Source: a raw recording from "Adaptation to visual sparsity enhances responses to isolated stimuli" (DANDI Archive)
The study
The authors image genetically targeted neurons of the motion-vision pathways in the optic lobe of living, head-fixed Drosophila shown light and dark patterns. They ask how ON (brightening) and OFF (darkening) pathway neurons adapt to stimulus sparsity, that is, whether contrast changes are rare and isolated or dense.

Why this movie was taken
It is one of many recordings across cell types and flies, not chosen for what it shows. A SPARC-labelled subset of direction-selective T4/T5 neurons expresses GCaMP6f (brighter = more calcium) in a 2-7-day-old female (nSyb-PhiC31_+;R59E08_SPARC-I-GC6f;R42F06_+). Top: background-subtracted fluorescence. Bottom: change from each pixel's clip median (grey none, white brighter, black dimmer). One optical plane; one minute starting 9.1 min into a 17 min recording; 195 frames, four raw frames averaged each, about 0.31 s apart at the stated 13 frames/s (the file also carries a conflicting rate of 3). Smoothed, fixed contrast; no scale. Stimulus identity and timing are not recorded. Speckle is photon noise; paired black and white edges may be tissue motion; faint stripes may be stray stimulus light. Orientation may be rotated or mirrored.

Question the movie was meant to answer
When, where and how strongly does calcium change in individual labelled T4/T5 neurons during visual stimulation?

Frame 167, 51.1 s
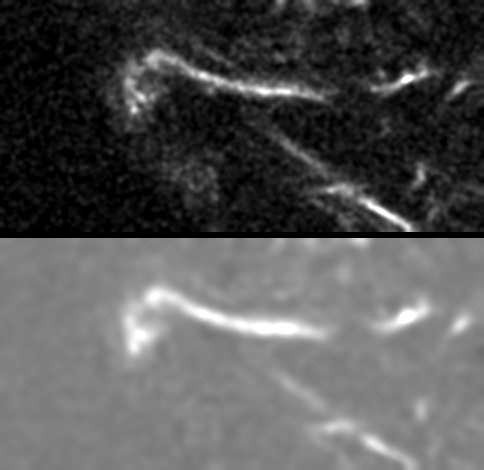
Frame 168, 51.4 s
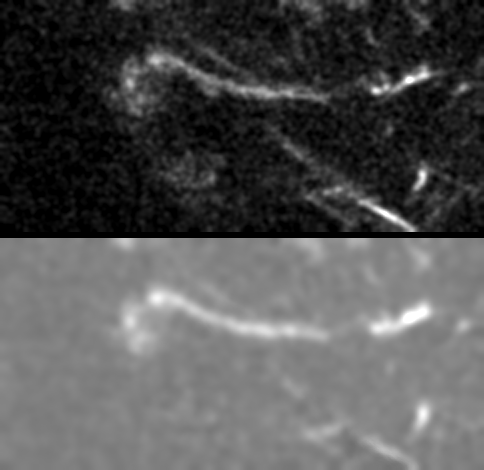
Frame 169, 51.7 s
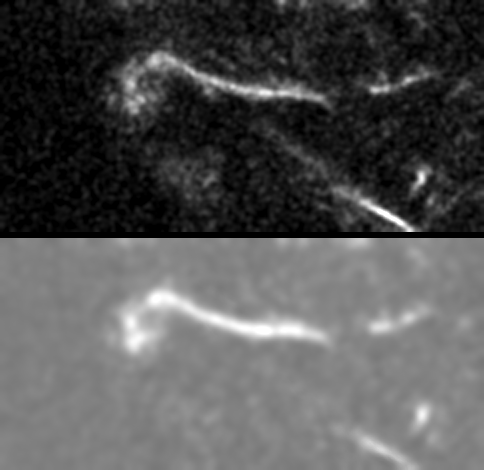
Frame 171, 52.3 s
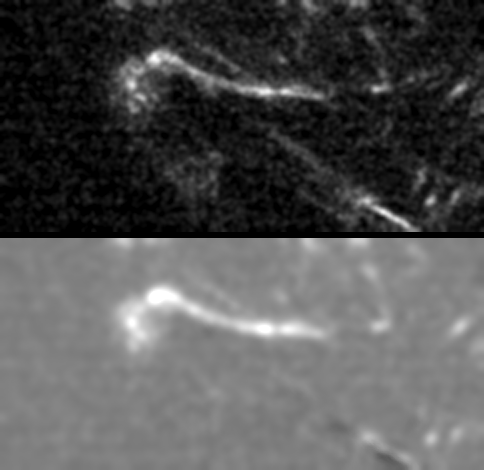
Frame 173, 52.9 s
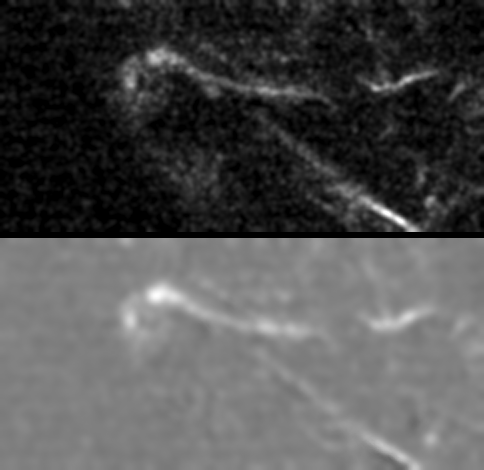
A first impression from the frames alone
One labelled T4/T5 neurite keeps its calcium signal raised for almost 9 s while labelled neighbours stay near baseline. Seen: the fibre, bend and curved process brighten together within one frame interval at 51.1 s. They stay above their median to the end, even in the dips near 52.9 and 57.5-58.2 s. The diffuse arbor and the spot beside the fibre hardly change. Established: T4/T5 motion responses are direction-selective, and GCaMP6f decays within about a second, so a rise this long needs ongoing or repeated calcium entry. Inference: this could be repeated preferred motion with little adaptation, a long depolarised state, or cell stress. The cause is not visible, and the study's interest in adaptation makes a signal that does not decline worth checking.

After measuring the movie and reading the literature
Fly motion neuron stays bright for nine seconds
One labelled motion-pathway neurite in one fly became several times brighter for the last nine seconds of the clip, as a run of separate calcium rises that followed smaller ones over the previous twenty seconds; the visual stimulus is unknown, and long responses to continued motion are already known in these cells.

The test that would decide the cause, alignment of this neurite's full 17-minute trace with the stimulus log, cannot be run here, nor can a red-reference control for depth. What follows concerns one neurite and one event in one fly.

The brightening is real. The curved process, bend and attached fibre stay above their earlier level in 29 of 29 frames from 167 on, at mean dF/F 2.6-3.4. Regions drawn from the rise could flatter this, but a region drawn only from earlier transients, and a box wide enough to tolerate motion, give the same 29 of 29. Photon noise is 1-2%. Movement and neighbouring signals, fitted on the baseline, predict a third or less of the observed brightness. The spot and arbor beside it change by only 7-14%.

The first reader's account is partly wrong. The neurite was not at rest before 51 s: its three parts brightened together in none of frames 1-90, in 14 of 67 frames from 91 to 157, and in all nine from 158 to 166. The signal is uneven, with eight fibre peaks. Not all labelled neighbours were quiet: the right wisp was raised in 19 of 29 frames, the right spot in 9, and another small patch over frames 163-180.

Some measurements go against a simple reading. Shifts explain 15-23% of the fluctuation during the event, and all nuisance signals 31-34%, so some peaks may be movement. The selected fast falls (0.4-1.1 s) suggest discrete events, but the net fall between frames 183 and 190 is 1.5 s in the fibre and 2.8 s in the bend. Separate events adding up describe the fibre well; a tonic component in the bend remains possible.

Long rises are not special to this neurite. Another T4/T5 fly has 13 such clusters; the second has none. Mi1 and Tm1 also have a few.

The best explanation, inferred rather than seen, is repeated or continuing visual drive. T4 and T5 calcium is known to stay raised for the whole duration of preferred-direction gratings (PMC10522332). What that paper leaves open is the build-up over about 20 s in a single neurite; a changing stimulus is the simplest cause, and sensitisation is untested. Weakening stripes after frame 140 hint at a screen change but do not fit the early quiet period.

Averaging four frames and showing one plane could not produce the rise. Cutting the recording into one minute hides how it ends, and all durations assume 13 frames/s. The abstract does not describe the event; the paper itself could not be read. Interest is low.

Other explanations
1. Slow gain increase in this neuron or a change of fly state (about 14%). For: events grow over about 20 s, and 2-3 other processes on the right rise at about frames 163-165, which fits a shared cause. Against: a new stimulus epoch gives the same picture. Test needed: stimulus log.

2. Long intrinsic depolarisation or cell stress (about 8%). For: not ended when the clip stops; the bend's net fall is 2.8 s and its fit needs near-continuous input. Against: fibre falls to 224 from 603, earlier graded events, and bursts that end in another fly. Test needed: full 17-minute trace.

3. Local depth change or motion as the cause of the sustained rise (about 4%). For: oblique-fibre correlation +0.53 and shift-related variance. Against: motion-tolerant box 29/29 frames, nuisance prediction far too small, adjacent spot unchanged. It may shape the peaks. Test needed: red reference.

4. Overlapping cells or a non-T4/T5 cell (about 4%). Synchrony of 0.89-0.96 favours one cell but is not proof.

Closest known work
Nearest: PMC10522332 (opened at the matching passages). T4 and T5 calcium increases for the full duration of preferred-direction sine gratings, reaching a plateau after about 1 s. Same: cell types, two-photon calcium, a seconds-long raised signal. Differs: known stimulus, averages over flies. Left as new: one neurite with a gradual build-up over about 20 s before a larger uneven rise, n=1, stimulus unknown.

PMC5047565 (opened): T4/T5 axon-terminal GCaMP5 responses during 4 s of grating motion; population signal, shorter.

PMC8371135 (opened): Tm9 and T5 responses to gratings, bars and noise; no comparable event in the passages read.

PMC13211874 (opened): transient-then-sustained flash responses in C2/C3 and Mi1, different cell types.

PMC7069908 (opened): review; no such event in the passages read.

PMC5582866 (abstract only): T4/T5 directional tuning.

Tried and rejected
- Photon noise, duplicate frames, whole-field brightening: rejected.
- Circular ROI choice: rejected by an ROI from earlier transients, 29/29 frames.
- Motion as the cause of the sustained rise: rejected by the nuisance fit and the motion-tolerant box. Motion as a contributor to the fluctuations: not rejected (15-34% of variance).
- Onset from rest at frame 167: rejected.
- All neighbours near baseline: rejected.
- Uniqueness: rejected.
- Averaging, projection, excerpting: single plane, no projection. Averaging four raw frames blurs about 0.3 s and cannot create a 9 s rise, but can hide or merge faster events. Subtracting each frame's dim background and the clip median cannot create a rise confined to one process. Excerpting does matter: the clip ends during the event, so its true length is unknown.
- Time base: durations assume 13 frames/s. At the conflicting rate of 3 they would be about 4.3 times longer; the stated 17-minute length itself uses the 13 frames/s rate.
- Stripe strength as stimulus timing: inconclusive.
- Event model: too flexible to exclude a tonic component, above all in the bend.

